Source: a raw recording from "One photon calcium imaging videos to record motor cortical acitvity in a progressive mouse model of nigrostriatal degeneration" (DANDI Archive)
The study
The authors imaged primary motor cortex (M1) repeatedly, at several ages, in MitoPark mice, which gradually lose nigrostriatal dopamine neurons, and in control mice, during a reach-to-grasp task. It asks how cortical activity and skilled movement relate to declining striatal dopamine.

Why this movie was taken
It is one of many recordings in the collection, not chosen for what it shows. This is control mouse ncb2691 at the 18-week age point, freely moving; reach times are not given. Virally delivered CaMKII-GCaMP6f labels excitatory neurons (listed as layer 5 corticospinal) and brightens as calcium rises when a neuron fires. A prism lens and head-mounted one-photon microscope view M1 from the side at 20 Hz. Left: fluorescence, with out-of-focus glow; blood vessels look dark. Right: local change from baseline (dF/F minus a 25 px blur, zeroed at each pixel's 25th percentile, -0.5% black to +6.4% white), which removes field-wide changes; vessel edges can also appear through motion or width changes. The excerpt is 0 to 59.45 s, 171 frames, each averaging 7 raw frames (0.35 s), so brief events are blurred. No motion or bleaching correction; scale not recorded; view may be rotated or mirrored.

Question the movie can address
Which places in the field change in brightness, when, and do they look like cells, vessels or motion?

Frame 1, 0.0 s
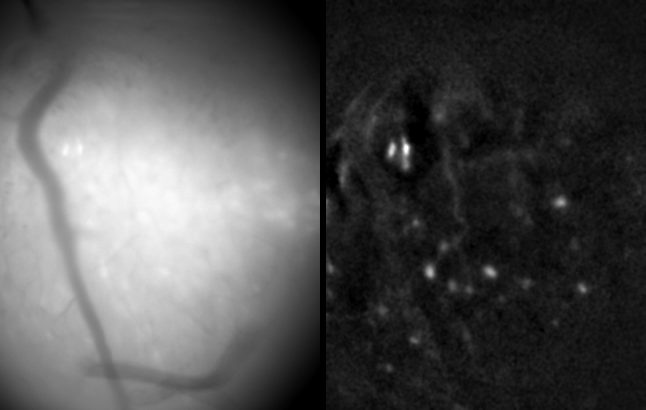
Excitatory neurons in this control mouse's motor cortex carry GCaMP6f, so firing that lets calcium into a cell body makes it brighter. The labelled cells are listed as layer 5 corticospinal neurons, whose axons project to the spinal cord and help shape reaching and grasping; in M1 generally, only a fraction of such cells are strongly active at once. Dopamine from the midbrain acts on striatal circuits linked to M1, and this animal provides the intact comparison for MitoPark mice. The excerpt can show which cells become active and for how long, but not which movement accompanies them.

At the start, activity is sparse. About half a dozen compact, soma-sized spots stand clearly above their own baselines, with fainter ones among them, mostly in the tissue away from the large vessel; these are probably neurons with raised calcium. The brightest is an elongated pair beside that vessel, also visible in the raw fluorescence. It may be active cells, but its streaked shape and dark surround leave tissue displacement possible. Blood absorbs light, so vessels appear dark; the faint winding line follows a small vessel and more likely reflects a change in its width or position than neuronal firing, as do the arcs along the large vessel.

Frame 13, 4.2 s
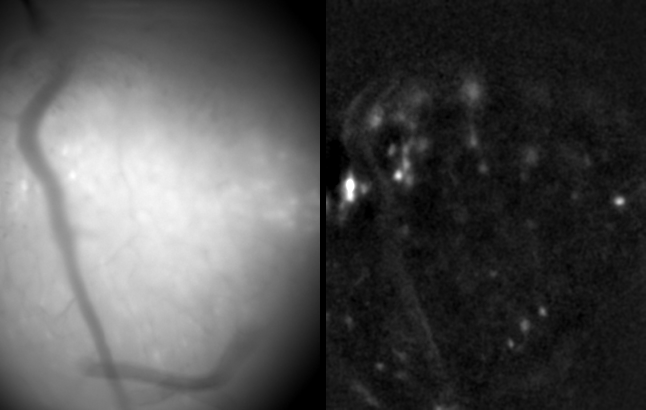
Active neurons hand over to one another within seconds: the compact tissue spots seen at the start have faded, others lit up across the field around 2 s, and by 4.2 s only a sparse, different set remains, including one near the far edge from the large vessel. GCaMP6f signals usually fall within about a second after a short burst, so this turnover fits brief firing in changing subsets of cells, though the accompanying behaviour is unknown.

Beside the large vessel, the bright pair dims in place while a spot just below it appears by 2.1 s and persists. Across the vessel, two spots are faint at 2.4 s, then a neighbouring group jumps at 3.5 s and is strong now, also in the raw fluorescence. These separate time courses favour active cells with prolonged or repeated firing over displacement; the pair's dark surround, noted earlier, is expected from blur subtraction. The vessel itself brightens and darkens along its length, probably through sideways tissue shifts of up to half a pixel, with width or blood-volume changes possible too. The diffuse glow near the top may be an out-of-focus cell.

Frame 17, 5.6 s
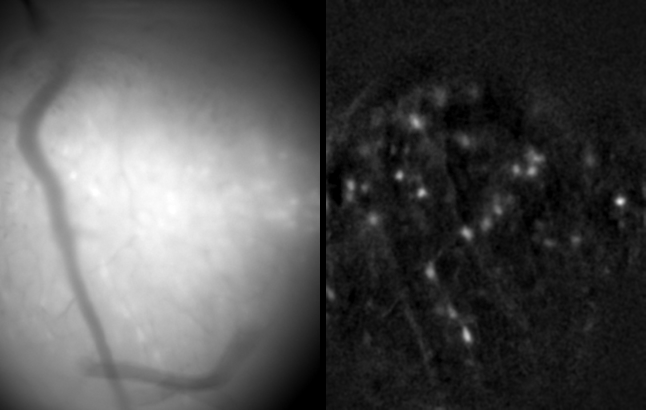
A new group of excitatory neurons probably becomes active together. Compact spots emerge across the central tissue at about 5.2 s and are much stronger by 5.6 s, including a diagonal row running from the small vessel to a cluster farther from the large one; several also brighten in the raw fluorescence. Onsets this close suggest shared input, perhaps linked to movement, though behaviour is unknown.

Meanwhile, the group across the large vessel fades steadily, the three spots near the lower vessel are gone by 4.9 s, and the diffuse glow near the top declines. The cell near the far edge stays bright throughout, so its firing is probably sustained or repeated.

The small winding vessel brightens along its length from 4.5 to 5.2 s, then largely loses that signal, with a dark flank by 5.6 s, as expected from a slight shift or width change. Spots at its bends strengthen as the line fades, favouring neighbouring cells, though some vessel contribution remains possible.

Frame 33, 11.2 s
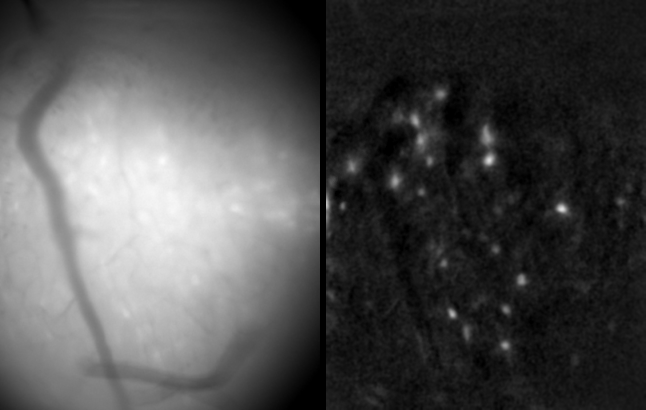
The same group of excitatory neurons surges again, falls silent and returns before a largely different set takes over. The diagonal row dips at 5.9 to 6.3 s, reaches a second, stronger peak at 6.6 s, weakens by 7.3 s and nearly disappears by 8.4 s, when activity is sparse. It returns in the same places by 8.8 s and peaks at 9.1 s, together with the lower pair and the compact cell between the large and small vessels, then fades from 9.8 s. Recurrence of the same spots fits cells repeatedly recruited by shared input, possibly around repeated movements, though behaviour is unknown.

By 11.2 s the row is silent while other cells are bright: a pair in the upper tissue, a group nearer the large vessel and an isolated cell toward the far edge, also visible in the raw fluorescence. The lower pair has partly dimmed, and the previously sustained far-edge cell is faint.

The small vessel's outline shows at 8.4 s without the row, strengthening the case that the row is cellular. The tissue shifts sideways by about a third of a pixel at that moment, enough to expose a vessel edge, whereas the row's brightness does not follow such shifts.

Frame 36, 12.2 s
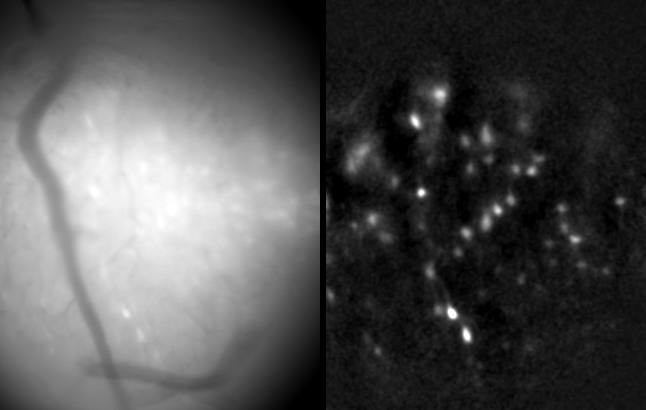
The diagonal row of excitatory neurons is recruited for a third time, now within a broader activation. Activity changes little until 11.5 s. By 11.9 s the row is back in its earlier places, the lower pair has brightened sharply and the compact cell between the large and small vessels has risen with them, as it did in the earlier episodes. All strengthen by 12.2 s, joined by a cell in the upper tissue near the large vessel and a cluster toward the far edge. The lower pair also brightens in the raw fluorescence, supporting real calcium rises.

Recruitment is selective: the isolated cell bright at 11.2 s and the lower cell of the upper pair fade as the row rises. A focus shift affecting the whole field is therefore less likely, and repeated shared input remains the better explanation.

Fine lines run from the lower pair as it peaks, possibly calcium-filled dendrites, though vessel edges could look similar. A broad glow lies over the large vessel's bend; blood does not fluoresce, so this is probably light spreading from active cells out of focus above or beside the vessel.

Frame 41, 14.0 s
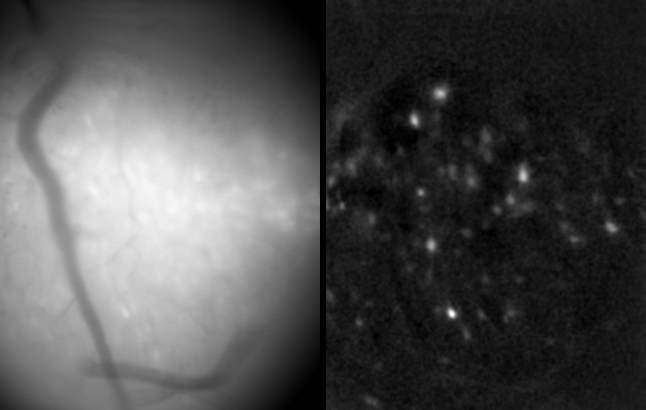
The broad activation breaks up as its neurons stop firing at different times. The diagonal row holds through 12.6 s, weakens by 12.9 s and is mostly faint by 13.6 s, with the end farther from the small vessel lasting longest. Of the lower pair, one cell fades quickly while its neighbour stays bright, so even adjacent cells probably differ in how long they fire. The two cells in the upper tissue near the large vessel also remain active.

Other cells join as the row declines: a cluster beside its far end and a group across the large vessel appear at 12.9 s, then weaken. By 14.0 s, separate cells beyond the row, near the small vessel and toward the far edge are bright, continuing the turnover between subsets.

At 13.3 s the large vessel darkens and the small vessel's outline brightens for a single frame, suggesting motion or blood-volume change. That outline seems to continue toward the lower pair, so the fine lines I called possible dendrites may be vessel edges.

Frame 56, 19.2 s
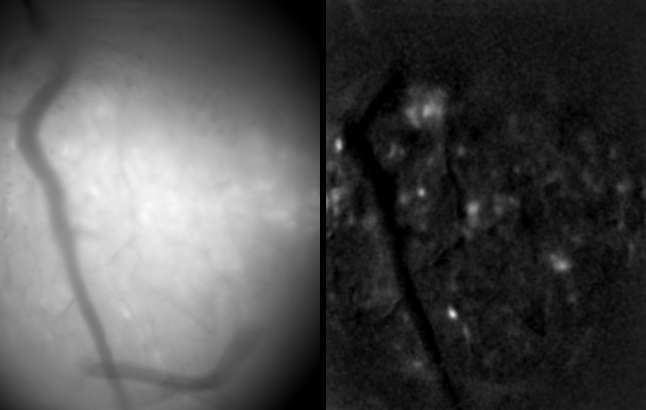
The diagonal row of excitatory neurons is recruited a fourth time. First the earlier subset fades by 14.7 s and different cells light up around 15.7 s. The row and lower pair are faintly active by 16.8 s, strong in their usual places at 17.5 s, weaker at 18.2 s and largely silent by 19.2 s. Peaks seen so far come about 2.5 to 5 s apart at uneven intervals, more like repeated input, perhaps with separate movements, than a fixed rhythm. One lower cell again outlasts its neighbour, and a cell between the large and small vessels also stays active.

By 19.2 s, the large vessel and fine branches darken. Part of this is sideways motion, since the tissue jumps by about a pixel between 18.2 and 18.9 s, leaving one flank of the large vessel bright. The vessel also darkens by about 5% in the raw fluorescence while its surroundings dim by about 3%, so brighter surrounding glow is not the cause. More absorbing blood, which can dim fluorescence in active cortex [PMC12119086], or a focus change would fit, but the lower crossing vessel does not follow. The broad patches in the upper tissue and beside the small vessel are less certainly neuronal.

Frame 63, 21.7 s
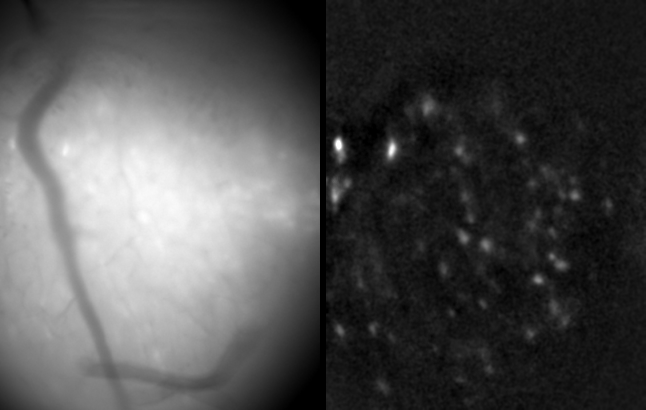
A different, widely scattered set of excitatory neurons becomes active after a brief lull. Compact spots are mostly weak at 19.9 s. By 21.0 s cells have brightened across the upper tissue, near the small vessel and toward the far edge, and a pair beside the lower end of the small vessel joins at 21.3 s. The elongated cell beside the large vessel's bend builds from 19.9 s to strong activity at 21.7 s. It sits exactly where one of the bright pair was at 0 s, now without its partner, so that pair was two cells rather than displaced tissue. Its neighbour across the vessel also strengthens; both show in the raw fluorescence, supporting sustained or repeated firing. The lower cell that outlasted its partner finally fades.

The large vessel's dark line nearly vanishes at 19.6 s and returns at 20.3 s because the tissue shifts back and forth sideways. In the raw fluorescence the vessel and the whole field stay 2 to 4% dim through most of 18.9 to 21.3 s, so a blood-volume or focus change lasting about 2.5 s remains possible. The upper patch, however, resolves into two compact spots at 19.6 s, so it is probably neuronal after all.

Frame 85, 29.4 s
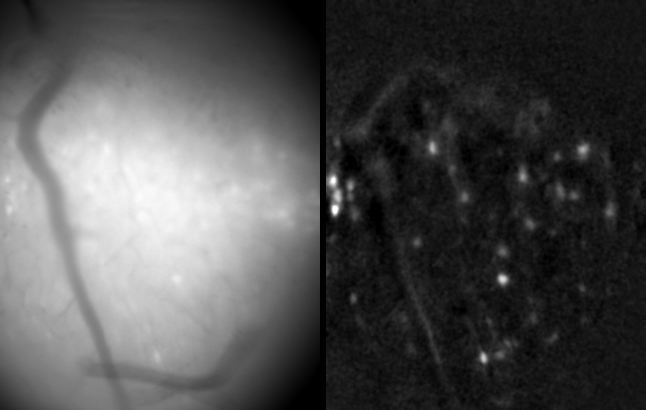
Sustained firing beside the large vessel probably passes from one local set of excitatory neurons to another. The elongated cell at the vessel's bend peaks at 22.0 s and declines unevenly, still strong at 25.2 s and nearly gone by 27.6 s; its upper neighbour across the vessel holds through 24.1 s, then fades more slowly. The lower group across the vessel jumps at 23.4 s, dips by 26.9 s and peaks at 29.4 s as several separate spots that rise and fall individually, also visible in the raw fluorescence. Because both sets are active together around 24 s, displacement of the same cells is unlikely.

Elsewhere, clusters toward the far edge peak around 24.1 s and fade. One central cell stands out at 25.2 to 25.5 s, then by 29.4 s different cells in the upper, central and lower tissue are strong, so recruitment keeps turning over.

At 26.9 s and again at 29.4 s the vessels gain adjacent bright and dark borders as the tissue shifts sideways by about 0.4 pixel, in opposite directions. The lines along the large and small vessels are therefore probably not neuronal.

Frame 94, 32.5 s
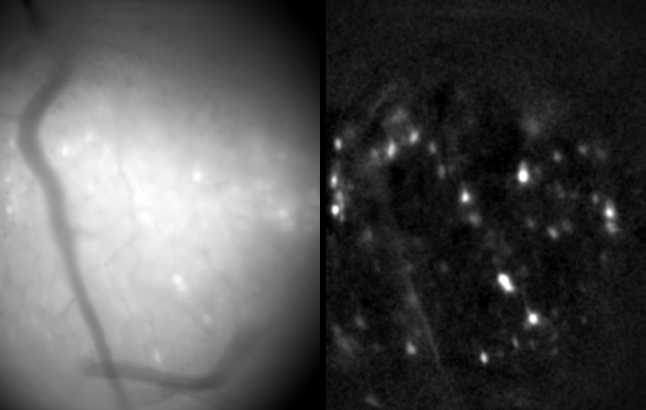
A scattered set of excitatory neurons in the central tissue becomes active twice in about three seconds. The cell beside the small vessel, one farther across the upper tissue and a central cell with its lower neighbour are bright around 30.1 s, weaken by 31.5 s and recover together by 32.5 s, the central cell also in raw fluorescence. Their shared dip and recovery suggests common input. The central spot elongates from 30.4 s, probably as an adjoining cell becomes active. A faint line toward the lower neighbour could be a neurite or a vessel edge.

Other cells follow their own courses. The group across the large vessel stays strong through 30.8 s, then declines, while the lower tissue cell dips at 31.5 s, rebounds at 31.8 s and falls again. Near the vessel's bend, two cells strengthen from about 32 s as their neighbour dims; one is the elongated cell that was active there from 20 to 26 s.

Vessel outlines vanish at 30.4 s, return by 31.5 s, peak at 32.2 s and fade as the cells brighten further. They peak when the tissue is shifted by half a pixel, so they mainly reflect motion, while the mismatch supports neuronal calcium in the cells.

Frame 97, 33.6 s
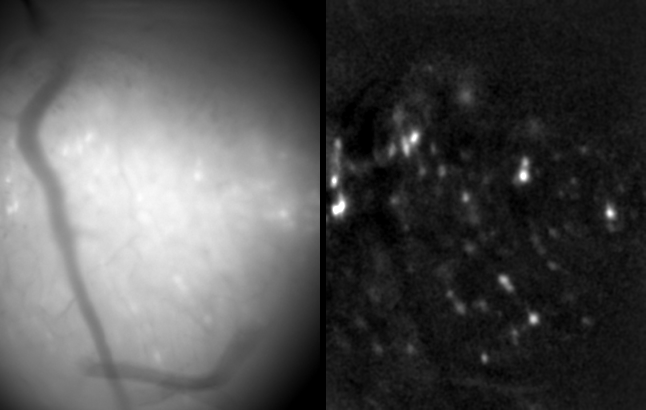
Activity shifts from the central neurons back toward the large vessel. The central cell dims steadily from 32.5 s, with its lower neighbour and the cell beside the small vessel also weakening, a decline over about a second that fits GCaMP6f decay after firing slows or stops. Across the large vessel, a cell in the lower group switches on beside the one already active and strengthens through 33.6 s. Near the bend, a cell emerges between two active ones at 33.2 s and strengthens as one neighbour fades. It lies where the brightest of the pair was at 0 s, so this neuron is probably firing again after a long silence; both gains also show in the raw fluorescence. The bright upper-tissue cell persists while an adjoining spot appears above it, probably a second cell or its dendrite. A small lower-central cluster rises from 32.9 s, peaks at 33.2 s and is already falling, suggesting a brief burst.

At 33.2 s, the large vessel and fine branches darken as the tissue shifts sideways by nearly half a pixel. Most of the shift has reversed by 33.6 s, but the vessel remains about 2% dim in the raw fluorescence, so a short blood-volume or focus change may contribute. The line between the central cell and its lower neighbour does not darken with them but fades with its cells, which modestly favours a neurite.

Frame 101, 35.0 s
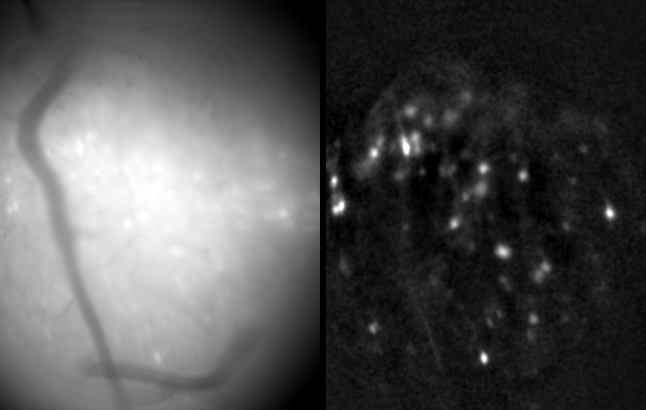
A staggered recruitment brings a new central set of excitatory neurons into activity as the earlier set declines. The central cell above the fading elongated one appears at 33.9 s and builds through 35.0 s. A cell beside the lower end of the small vessel and a pair farther from the large vessel are clear by 34.6 s, and two cells nearer the small vessel jump up only at 35.0 s. This is not the diagonal row of the first 20 s: its sites stay at baseline and the newly active cells sit elsewhere, so a different subset has been recruited, with onsets spread over about a second. The bright upper-tissue cell dims meanwhile.

Near the large vessel's bend, the newly active cell overtakes its fading neighbour by 34.3 s, and several cells around it light up from then on. A thin line rising from it brightens with it and is probably its apical dendrite, which a side view of layer 5 can capture, though a vessel edge remains possible. The group across the vessel stays active, slightly weaker by 35.0 s.

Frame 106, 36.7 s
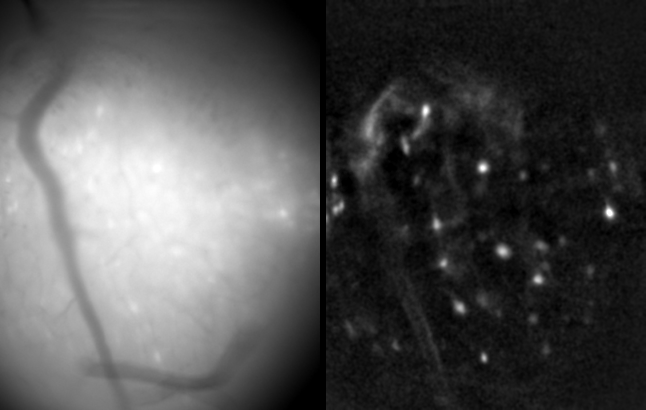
Excitatory neurons hand over again, but on separate schedules. The cell in the upper central tissue jumps up at 35.3 s and stays strong, also in the raw fluorescence, so it probably keeps firing or fires repeatedly, while its lower neighbour fades by 36.4 s. The central cell dims through 36.0 s and recovers by 36.7 s. A lower-central cell emerges at 35.7 s and peaks at 36.4 s, when two cells nearer the large vessel appear. This spread in timing suggests separate drives rather than one shared event. The far-edge cell holds near its peak after building since about 29 s, so its firing is unusually sustained, and its constancy argues against tissue displacement.

Near the vessel's bend, the earlier cluster declines from 35.3 s. A curved streak strengthens around 36.0 s, then a compact spot at its upper end brightens sharply, also in the raw fluorescence; this is probably a newly active cell, with the streak either a dendrite or adjoining cells. An arc along the vessel's inner border also grows, by about 10% in raw fluorescence. Sub-pixel motion at that edge would give only about 1%, and the opposite border rises less than half as much, so out-of-focus active cells beside the vessel explain it better than motion or a width change; the vessel's absorption would give the glow its sharp edge.

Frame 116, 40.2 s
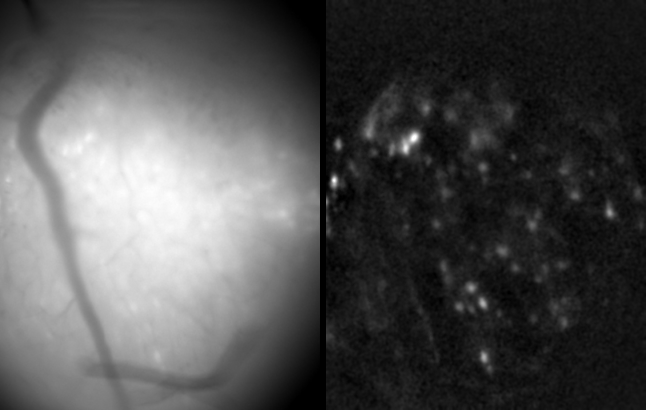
Strong activity beside the large vessel's bend probably passes between touching excitatory neurons. The spot at the streak's upper end dims by 37.4 s while cells at its base brighten sharply, also in the raw fluorescence. One lobe dominates through 37.8 s, its upper neighbour overtakes it by about 39.2 s and remains the stronger at 40.2 s as both decline. These separate courses make adjoining cells a better explanation for the lower streak than the dendrite I also considered.

Elsewhere, neurons drop out and join gradually. The upper-central cell has fallen to about half by 38.5 s, and the central cell fades from about 39 s. In the lower tissue, two neighbouring cells are bright together at 38.5 s; one then declines while the other, rising since 37.4 s, peaks around 38.8 s and outlasts it. By 40.2 s another lights up above them.

The arc at the bend peaks at 38.5 s, about 17% above its baseline in raw fluorescence and confined to the vessel's inner border, with a compact spot flashing beside it. Tissue shifts of under half a pixel cannot produce this, so it is probably a calcium rise in out-of-focus cells next to the vessel. The sharp borders lower down the vessel at 37.8 s do coincide with a sideways shift. Soft upper patches are probably out-of-focus cells.

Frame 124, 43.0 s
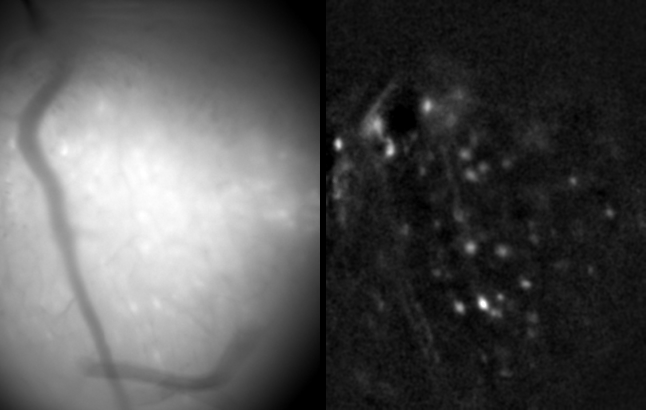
Neighbouring excitatory neurons in the lower tissue take turns firing. One of the lower cells brightens sharply by 41.3 s and stays high through 42.0 s. It dims by 42.7 s as its neighbour rises, and the neighbour is the stronger by 43.0 s. Both keep their places and show in the raw fluorescence, so displacement explains this poorly. The lowest cell fades meanwhile.

In the central tissue, three cells near the small vessel light up at 42.0 s. One persists while the other two weaken, and by 42.7 s other cells have joined above and beside it, so the newly active set is already turning over. Across the large vessel, the upper cell that was active from 18 to 27 s is strong again from 41.3 to 42.7 s.

At the bend, the touching cells decline, but the elongated one nearest the vessel follows its own course, rising to 41.3 s, dipping at 42.0 s and recovering by 43.0 s. A cell farther along the upper tissue rises from 41.6 s and stays strong. Between them a round area falls below its usual level from 42.0 s in the local-change signal, but its raw fluorescence does not drop below its baseline, so blur subtraction beside bright structures explains it better than a cell gone quiet.

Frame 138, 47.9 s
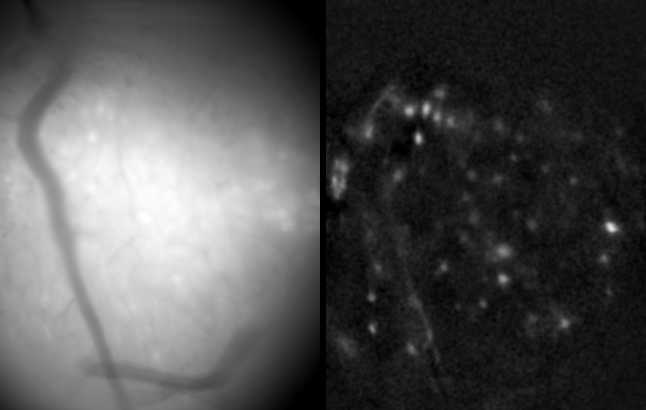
After a lull, a compact set of excitatory neurons becomes active in the upper tissue near the large vessel's bend. Most cells are faint by 44.8 s, including those bright at the bend earlier. Two upper-tissue cells stand out by 46.2 s, and by 47.2 s they belong to a short row of separate spots with another cell below. This set persists to 47.9 s, partly visible in raw fluorescence, so shared local input is plausible.

The lower pair recovers at 45.5 s with similar strength; its second cell again dominates at 46.2 s, echoing the earlier turn-taking, and both then fade. Two cells across the lower large vessel peak near 47.2 s, and a far-edge cell is strongest at 47.9 s.

The large vessel is bright at 43.7 s, dark at 46.2 s and bright again by 47.2 s, out of step with the cells. The bright and dark frames match opposite sideways tissue shifts of about half a pixel, and the raw vessel brightness barely changes at 46.2 s, so the darkening there is motion rather than blood or focus. The round dip weakens when neighbouring cells are quiet and deepens as they brighten, in keeping with blur subtraction.

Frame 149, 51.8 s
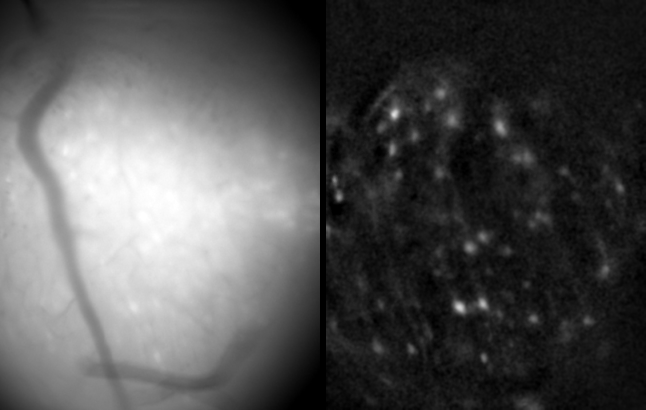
Activity in the upper tissue passes from one row of excitatory neurons to another set around it. The earlier row narrows to one dominant cell at 48.6 s, which has dimmed by 49.7 s, while a cell below the bend lights up and persists through 50.4 s; it occupies the place of the spot below the opening pair at 2 to 5 s. From 51.1 s, cells brighten nearer the large vessel's bend, one of them after a brief flash at 48.6 s, and farther across the upper tissue. One cell of the old row remains faintly visible beside them, so these are separate neurons rather than a displaced row.

Three neighbouring cells in the lower central tissue probably fire in relay: the middle one brightens by 49.3 s, one flanking cell joins by 50.4 s and the other briefly near 50.8 s. By 51.8 s the flanking two are strong while the middle one has faded. The flanking two are the same cells that took turns from 41 to 46 s, now active together.

Across the large vessel, the group shrinks to two spots and then dims. The large vessel's lower line nearly vanishes at 50.4 s, returns at 51.1 s and fades again, following small sideways shifts and independent of these cells.

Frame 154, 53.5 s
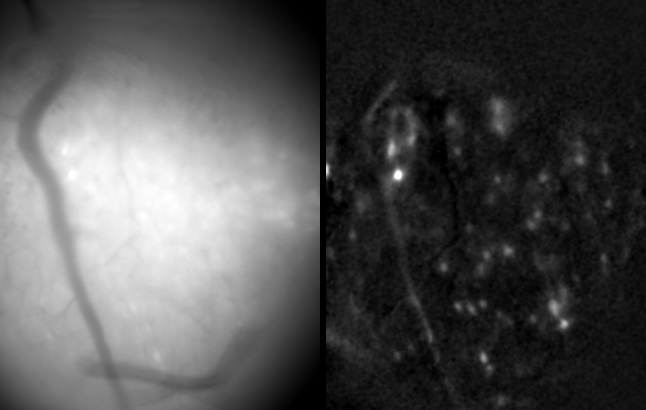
The excitatory neuron just below the large vessel's bend begins strong firing again, after its spell from 48.3 to 50.4 s. It is weak at 52.8 s, jumps by 53.2 s and is brighter still at 53.5 s, clearly visible in raw fluorescence. This fast rise in one fixed, soma-sized spot fits a burst of spikes. A loop above it strengthens at the same time; its brighter lower arm is probably another active cell, at the site of the elongated cell active there before, but the rest could be dendrites, adjoining cells or tissue motion.

The flanking cells of the lower central trio decline from 52.5 s, and by 53.5 s the middle one has rejoined them at similar, weak brightness, so their firing overlaps more than the relay I suggested. Farther out in the lower tissue, a small cluster builds from 53.2 s as the lowest pair also brightens.

The small vessel darkens and sharpens from 52.5 s while the large vessel's lower length brightens. The tissue is shifted sideways by up to about half a pixel through this period, and the brightness on either side of both vessels follows such shifts throughout, so motion explains the opposite changes better than dilation. Its onset precedes the neuron's jump, supporting real calcium there.

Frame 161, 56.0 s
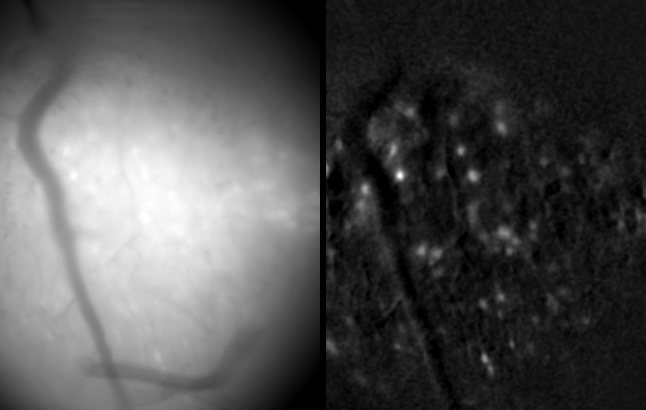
The neuron below the large vessel's bend keeps firing while activity turns over around it. It stays bright through 54.6 s and only partly dims by 56.0 s, longer than one short burst should last, so repeated spiking is likely. Near the small vessel, one cell peaks at 54.2 to 54.6 s, a neighbour appears at 55.3 s, and another strengthens by 56.0 s; their separate positions fit successive recruitment rather than displacement. The central cell peaks at 54.2 s, the far lower cluster breaks up, and the lowest pair flares together at 55.3 s, then declines.

From 55.6 s, a central cluster and cells between the two vessels become active, and a group across the large vessel resolves a compact spot. As these appear, the large vessel swings from bright to dark and the far tissue turns mottled. This is the largest sideways movement of the excerpt, about one pixel between 54.9 and 56.0 s, with no fall in the raw brightness of the vessel below its usual level, so motion rather than blood volume accounts for the vessel and probably adds to the diffuse glow. The loop fills into a soft patch during that swing, making dendrites less likely there.

